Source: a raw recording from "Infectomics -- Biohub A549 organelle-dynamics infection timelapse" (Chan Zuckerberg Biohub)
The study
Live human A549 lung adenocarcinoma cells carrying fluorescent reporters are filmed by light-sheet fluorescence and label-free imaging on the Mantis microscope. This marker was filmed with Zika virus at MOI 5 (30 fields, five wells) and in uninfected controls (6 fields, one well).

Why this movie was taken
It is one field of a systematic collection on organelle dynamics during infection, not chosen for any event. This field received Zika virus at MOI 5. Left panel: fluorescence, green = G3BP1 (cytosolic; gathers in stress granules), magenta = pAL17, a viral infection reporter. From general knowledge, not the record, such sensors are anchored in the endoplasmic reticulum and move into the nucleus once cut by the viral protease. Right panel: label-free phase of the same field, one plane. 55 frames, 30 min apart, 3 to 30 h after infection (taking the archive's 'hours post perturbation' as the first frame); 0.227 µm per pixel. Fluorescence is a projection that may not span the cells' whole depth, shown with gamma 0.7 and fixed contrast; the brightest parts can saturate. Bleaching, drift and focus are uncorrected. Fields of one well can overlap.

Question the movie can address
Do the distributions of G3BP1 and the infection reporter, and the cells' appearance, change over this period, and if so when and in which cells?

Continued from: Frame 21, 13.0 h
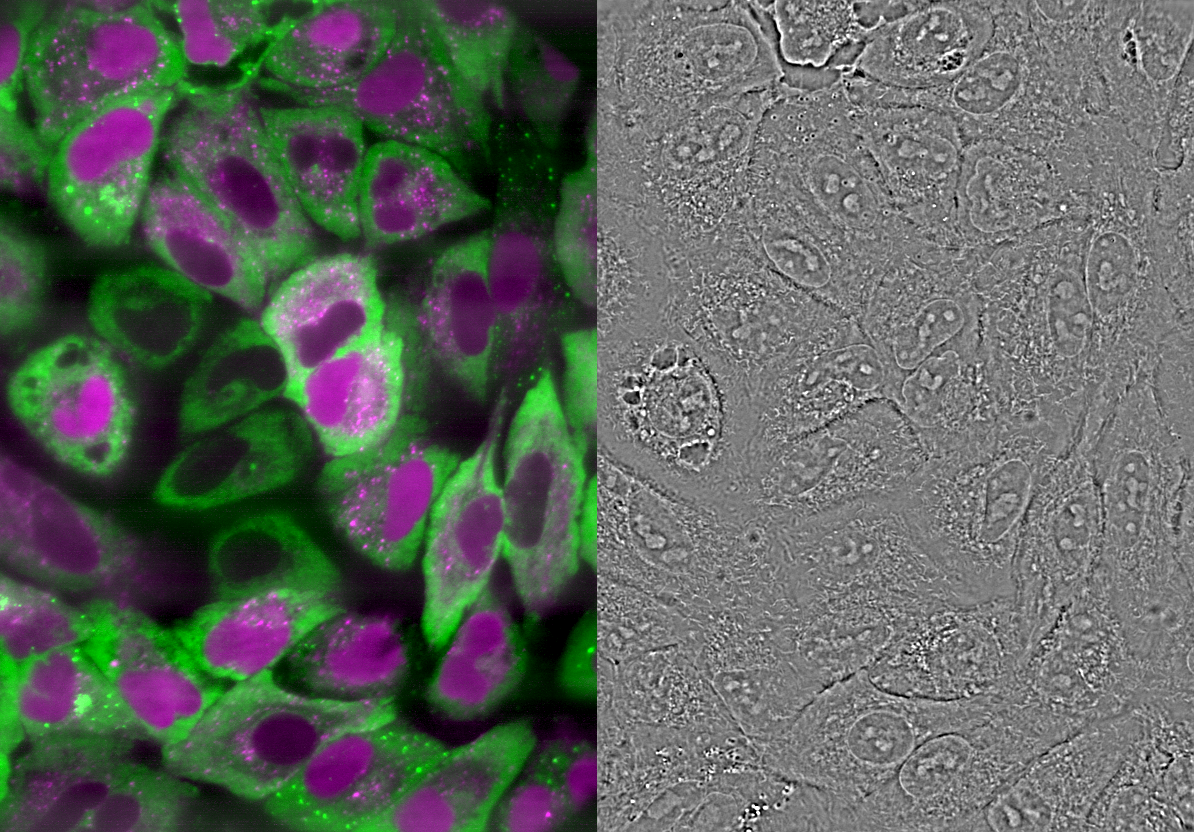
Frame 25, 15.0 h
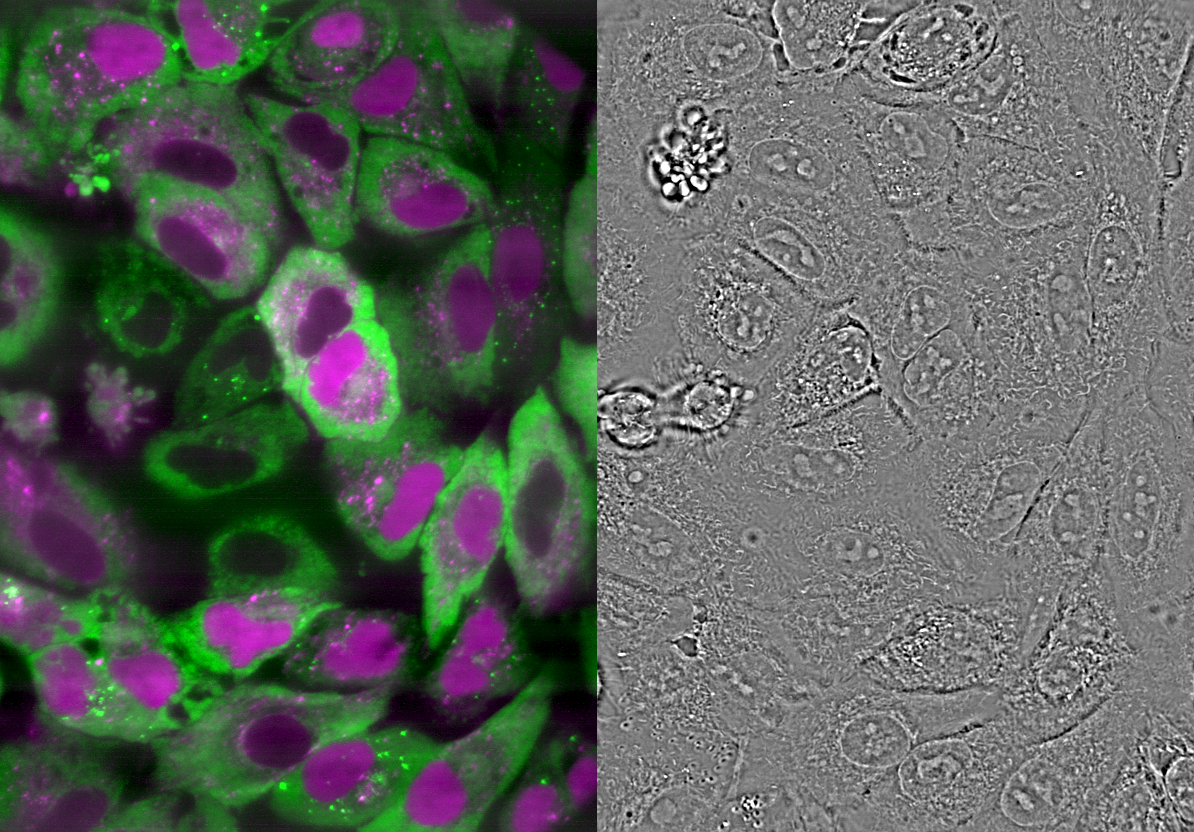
The granule-bearing upper-left cell now dies. It is still spread at 13.5 h with coarse G3BP1 granules beside a pAL17-filled nucleus, but by 14.0 h it has collapsed into a cluster of blebs, with separate pAL17-rich bodies that are probably nuclear fragments. This fast collapse resembles apoptosis, so granules did not prevent death, though the movie cannot show they caused it.

The vacuolated left cell divides instead. By 13.5 h pAL17 has spread through the whole cell, as expected when the nuclear envelope breaks down. The cell rounds by 14.0 h, its vacuoles shrink, and at 14.5 h a central bar in phase is consistent with a metaphase plate. By 15.0 h two small bodies lie side by side, joined by a bridge and blebbing, as cells often do while exiting mitosis. A cell with bright nuclear pAL17 and large vacuoles can thus still enter mitosis, so vacuolation is not yet a commitment to die, though the heavy blebbing leaves the daughters' survival open.

G3BP1 puncta arise in a central reporter-poor cell by 13.5 h and persist; its upper neighbour forms them by 14.5 h. Their dark nuclei may hide infection because they carry so little reporter. The lower central cell stays pAL17-bright, supporting sustained cleavage, while several lower-left cells show both granules and vacuoles.

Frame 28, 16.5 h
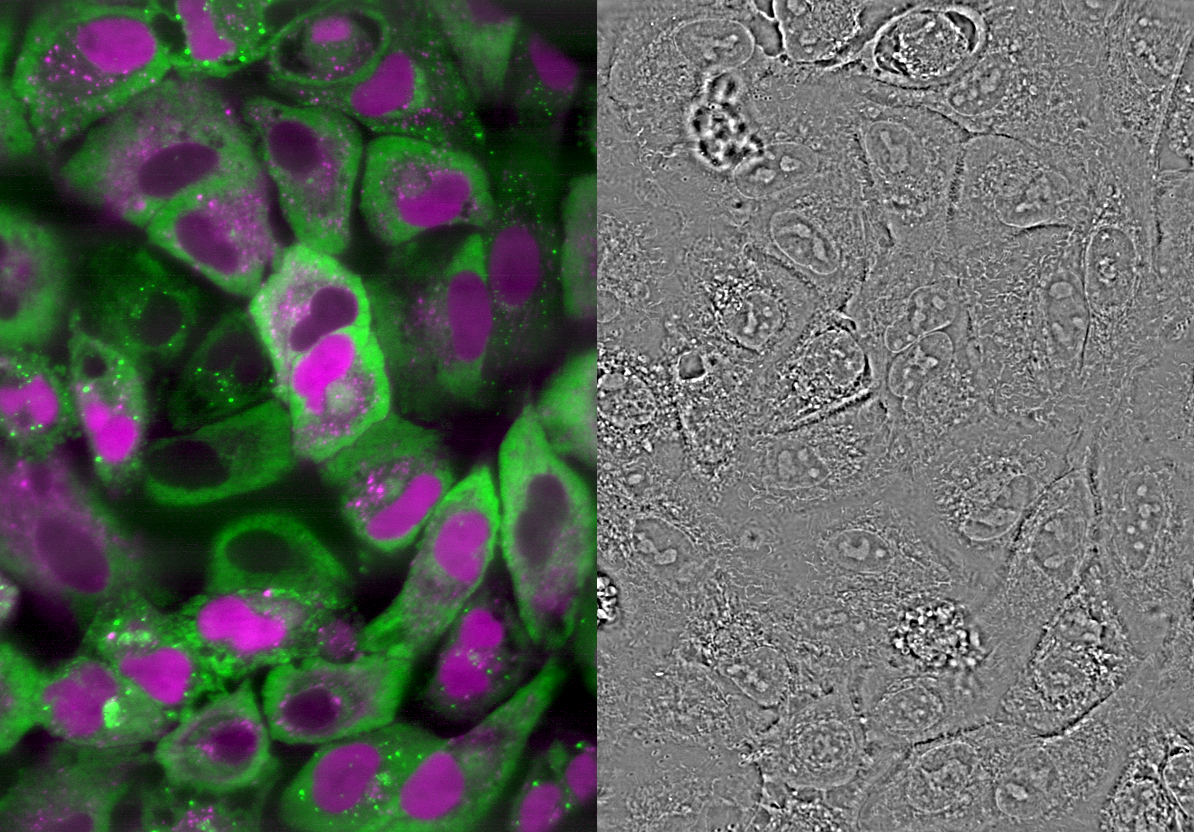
The left cell completes its division despite bright nuclear pAL17 and vacuoles. Its two blebbed daughters respread by 15.5 h with pAL17-filled nuclei, although one nucleus looks lobed or split and that daughter holds a vacuole. G3BP1 is mostly smooth at first, then puncta appear in both daughters by 16.0 h and persist, as if stress resumed soon after mitosis. A dim-nucleus cell near the bottom also divides, and its daughters' nuclei stay dim at 16.5 h, consistent with little cleaved reporter.

Other cells die. A pAL17-bright lower cell contracts by 16.0 h, then collapses by 16.5 h into a granular clump with little remaining fluorescence, probably from membrane rupture, though lifting out of the imaged depth could contribute. A granule-bearing cell at the left edge also shrinks and blebs.

G3BP1 assemblies keep remodelling nearby. In the lower-left cell that built a compact juxtanuclear mass hours earlier, the mass had loosened into separate foci by 14.0 to 15.0 h and draws together again by 16.5 h. Its pAL17-bright neighbour trades diffuse G3BP1 for puncta. In the central pAL17-bright cell, a pale rounded body holding G3BP1 and pAL17 now sits beside the nucleus, which bends around it; this could be viral replication membranes or an aggregate.

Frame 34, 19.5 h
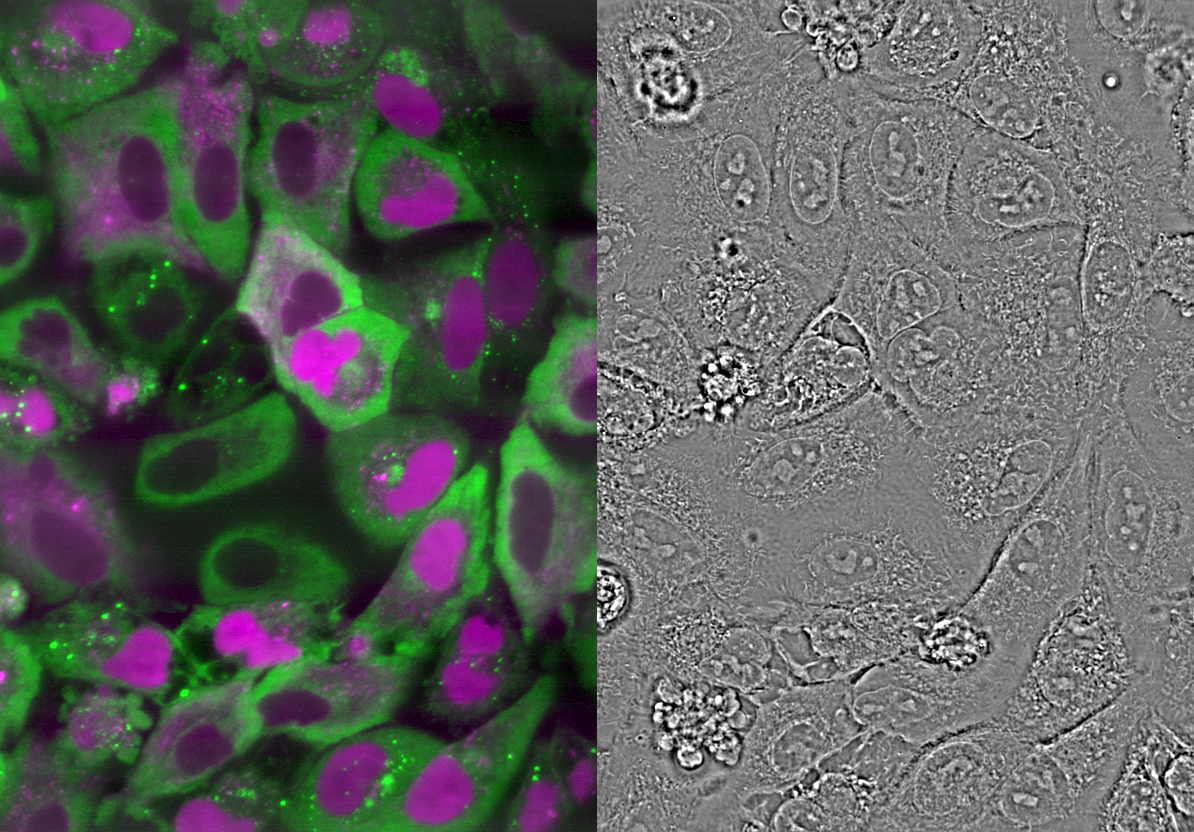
Death is now claiming the cells with the longest history of stress, and its last step is fast. The vacuole-bearing daughter of the left cell keeps its pAL17-filled nucleus while its vacuoles merge into one large cavity by 19.0 h, then collapses into a small blebbed clump by 19.5 h. Slow vacuolation followed by abrupt failure fits paraptosis-like death, although the final blebbing also resembles apoptosis. In that half hour, the lower-left cell with clustered G3BP1 granules also breaks into blebs, and the vacuolated top-edge cell gives way to debris.

New responders appear meanwhile: a right-central cell fills with G3BP1 foci at 17.5 h, and the upper-left-corner cell follows by 18.0 h. Such foci are not a stable end state. The pAL17-bright lower cell is densest in them around 17.0 to 17.5 h, then loses many, vacuolates and retracts by 19.5 h. Their loss could reflect G3BP1 remodelling or failing cell physiology.

The body in the central cell's nuclear notch persists, and a similar one beside the nucleus of the cell to its lower right becomes richer in G3BP1. In Zika-infected liver-derived cells G3BP1 gathers at double-stranded RNA (PMC6613768), so these may be viral replication sites. Dark-nucleus neighbours mostly remain smooth and spread.

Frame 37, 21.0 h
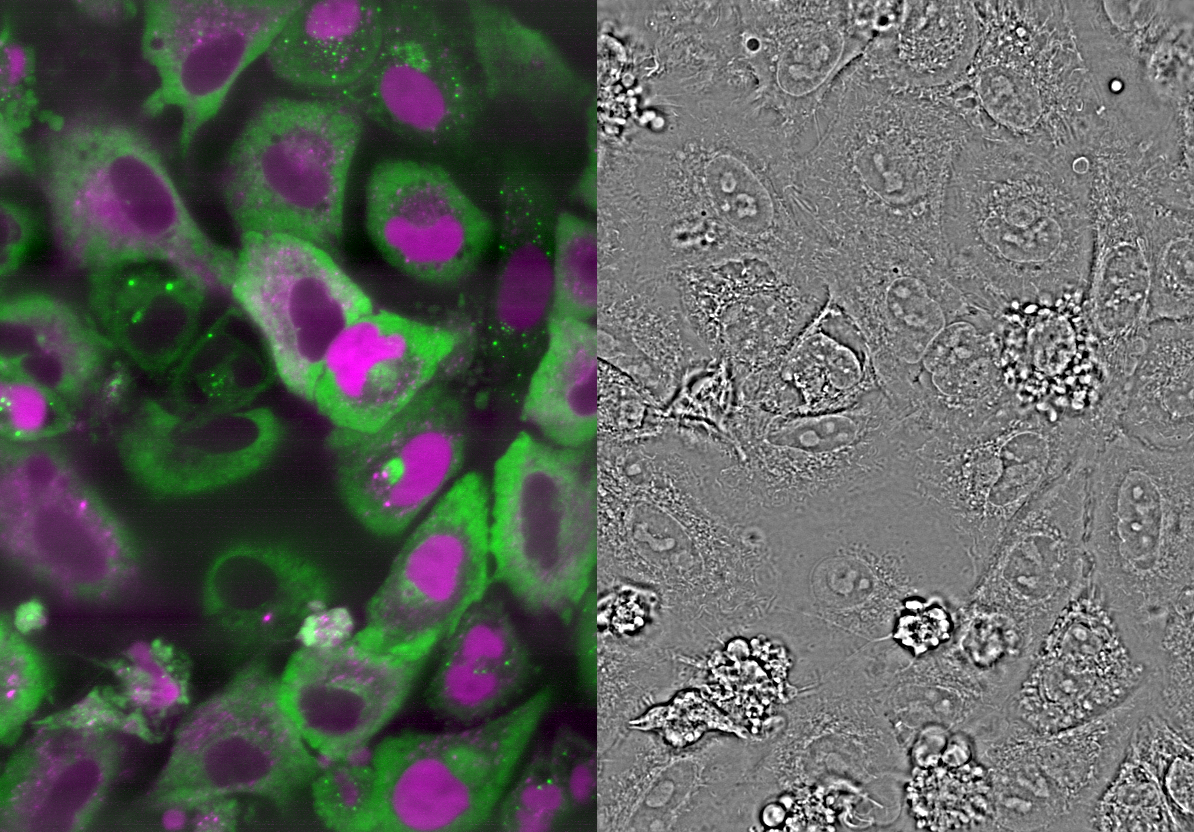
Death now spreads quickly among the cells with bright nuclear pAL17. The lower cell that had lost its granules and vacuolated collapses into blebs by 20.0 h, and its nuclear signal disperses. Two granule-bearing neighbours, one beside it and one near the bottom edge, follow by 20.5 h, and the upper-left-corner cell by 21.0 h. Each was still spread half an hour earlier, so hours of stress end in an abrupt collapse. This probably reflects caspase activation or failing membranes, which these markers cannot separate.

G3BP1 foci often dissolve shortly before death. The right-central cell was crowded with them at 17.5 to 19.0 h and has lost most by 20.5 h; at 21.0 h it blebs and loses nearly all fluorescence, as rupture would cause, though rising out of the imaged depth would look similar. The upper-left-corner cell likewise has smooth G3BP1 in the frame before it collapses. A neighbour keeps its own foci throughout, so focus alone does not explain the loss. Smooth G3BP1 at one moment therefore does not mean an unstressed cell.

Bright nuclei do not set a fixed clock: the central cell survives, while its lower-right neighbour's G3BP1 draws into a compact juxtanuclear body. Dark-nucleus cells remain mostly intact, and one migrates toward the top edge, where cells have been lost.

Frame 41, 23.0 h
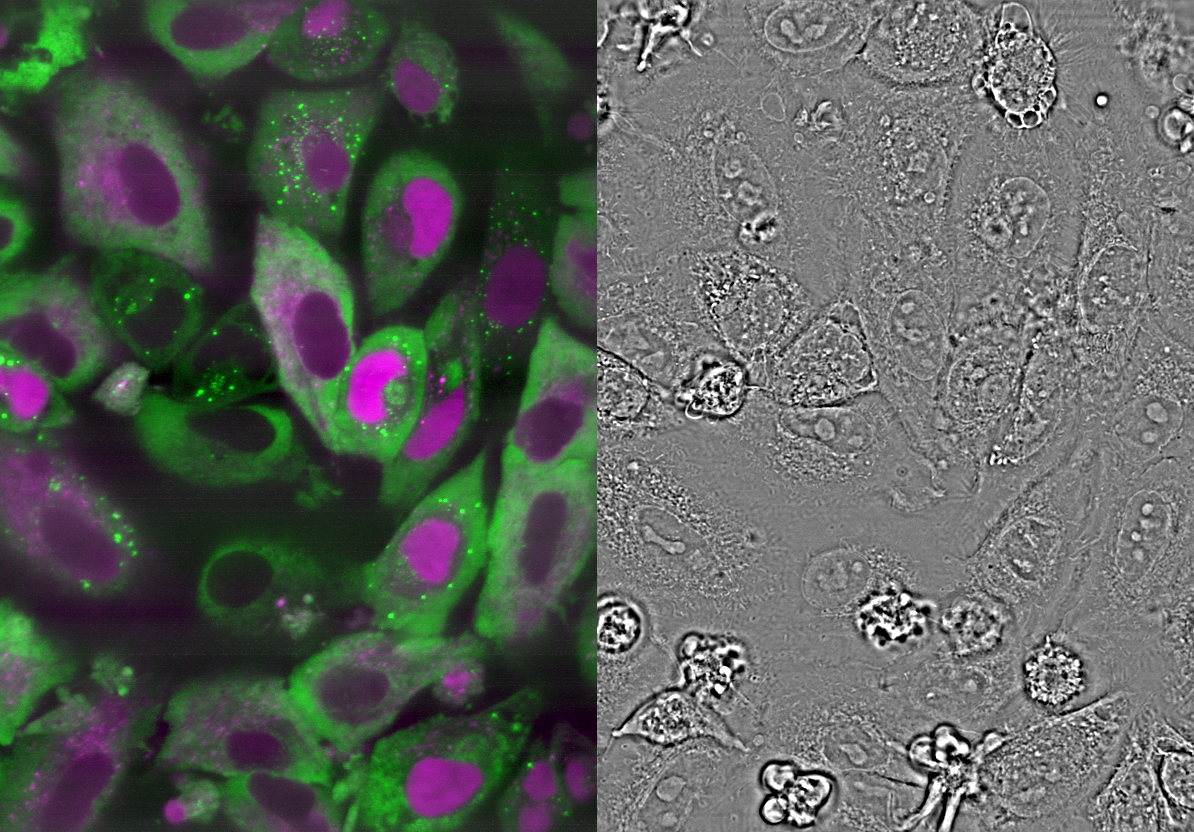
Stress granule assembly now spreads to cells that had stayed smooth, including some with little nuclear pAL17. The upper-central dark-nucleus cell has diffuse G3BP1 at 21.0 h but is full of foci by 21.5 h. They stay near their peak until 22.5 h and are already fewer and smaller at 23.0 h. Such rapid condensation suggests a sudden translation block. Its nuclear pAL17 rises only slightly over the same hour. Viral RNA sensed before much cleavage, an insensitive reporter, or stress from dying neighbours could explain it. A dim-nucleus left cell gains foci only by 23.0 h.

Bright-nucleus cells respond too: the central cell compacts and gains puncta by 22.0 h, as does the cell below the juxtanuclear-body cell. The juxtanuclear body loses much of its G3BP1 signal by 23.0 h as its cell elongates into space left by the blebbed right-central cell, so this assembly is probably dynamic.

Death still ends abruptly: a lower-right cell with bright nuclei collapses by 21.5 h, while a top cell retracts with large bubble-like blebs only between 22.5 and 23.0 h.

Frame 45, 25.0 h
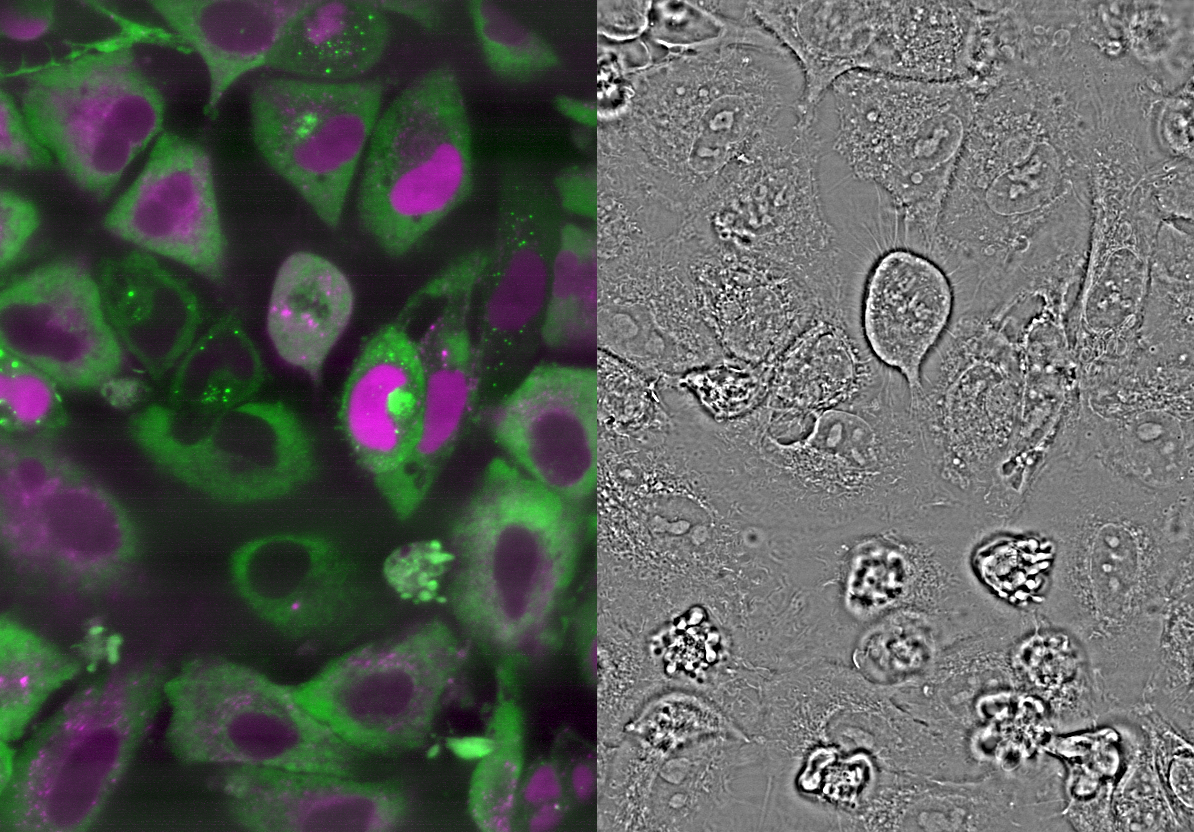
The cells now follow different fates: those with little nuclear pAL17 recover from stress or divide, while several with bright nuclei die. In the upper-central dark-nucleus cell, scattered G3BP1 foci thin out from 23.5 h and leave a small juxtanuclear cluster by 24.5 to 25.0 h. The dim-nucleus left cell loses its foci over the same period. G3BP1 is diffuse again and both stay spread, so granule assembly is reversible; translation probably resumes, though it is not measured.

Two granule-bearing cells with bright nuclei instead collapse into blebs, by 23.5 h in the one below the central cell and by 24.0 h near the bottom edge.

The central cell keeps its bright nucleus while G3BP1 concentrates in the body within the nuclear notch as its peripheral puncta change little, consistent with recruitment to viral replication membranes or an aggregate.

An upper-left dim-nucleus cell rounds by 24.0 h and divides by 24.5 h. The central cell's dark-nucleus partner rounds by 25.0 h with a G3BP1-excluding centre, probably chromosomes in mitosis.

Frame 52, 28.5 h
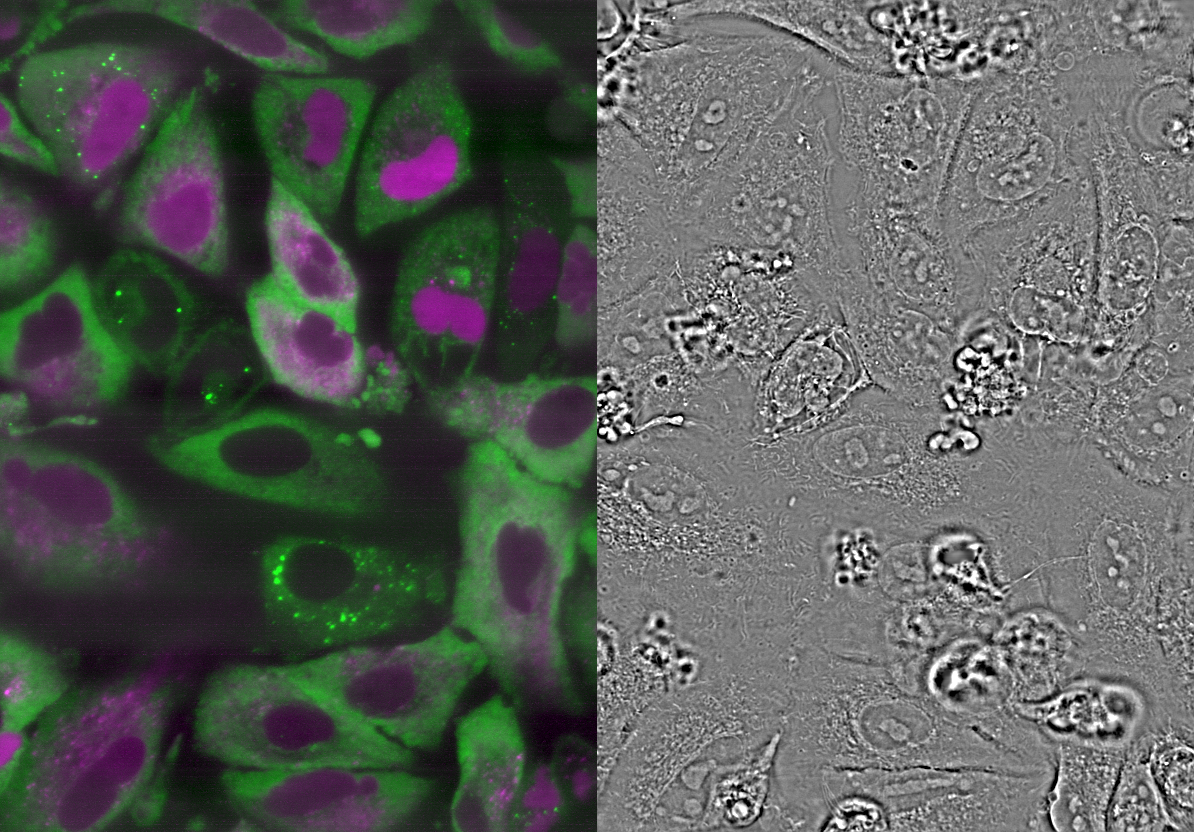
The central pAL17-bright cell finally dies, about 15 hours after its nucleus filled. Its G3BP1-rich body stays in the nuclear notch through 27.5 h; by 28.0 h the cell has collapsed into blebs around a shrunken nucleus, and by 28.5 h the nuclear signal has largely dispersed. Apoptosis or a late paraptosis-like failure remains possible. Its right neighbour survives with a now bilobed nucleus and a faint juxtanuclear body. The granule-bearing bright-nucleus cell at the left edge collapses by 26.0 h.

The central cell's former dark-nucleus partner completes mitosis by 26.0 h, and its daughters spread while nuclear pAL17 stays dim and flat.

Infection is probably still advancing. The two upper-left cells, daughters of the division seen at 24.5 h, keep gaining nuclear pAL17 through 28.5 h, by half in one and about twofold in the other. Refilling after mitosis should be over sooner, as it is in the partner's daughters, so new cleavage is likely. One of the two gains G3BP1 foci by 28.5 h. The upper-central cell loses its residual granule cluster while its moderately bright nucleus changes little, so its stress resolved without a clear further rise in cleavage. A reporter-poor lower-central cell stays smooth until 28.0 h, then fills with foci within half an hour, consistent with sudden translation arrest that pAL17 cannot report.

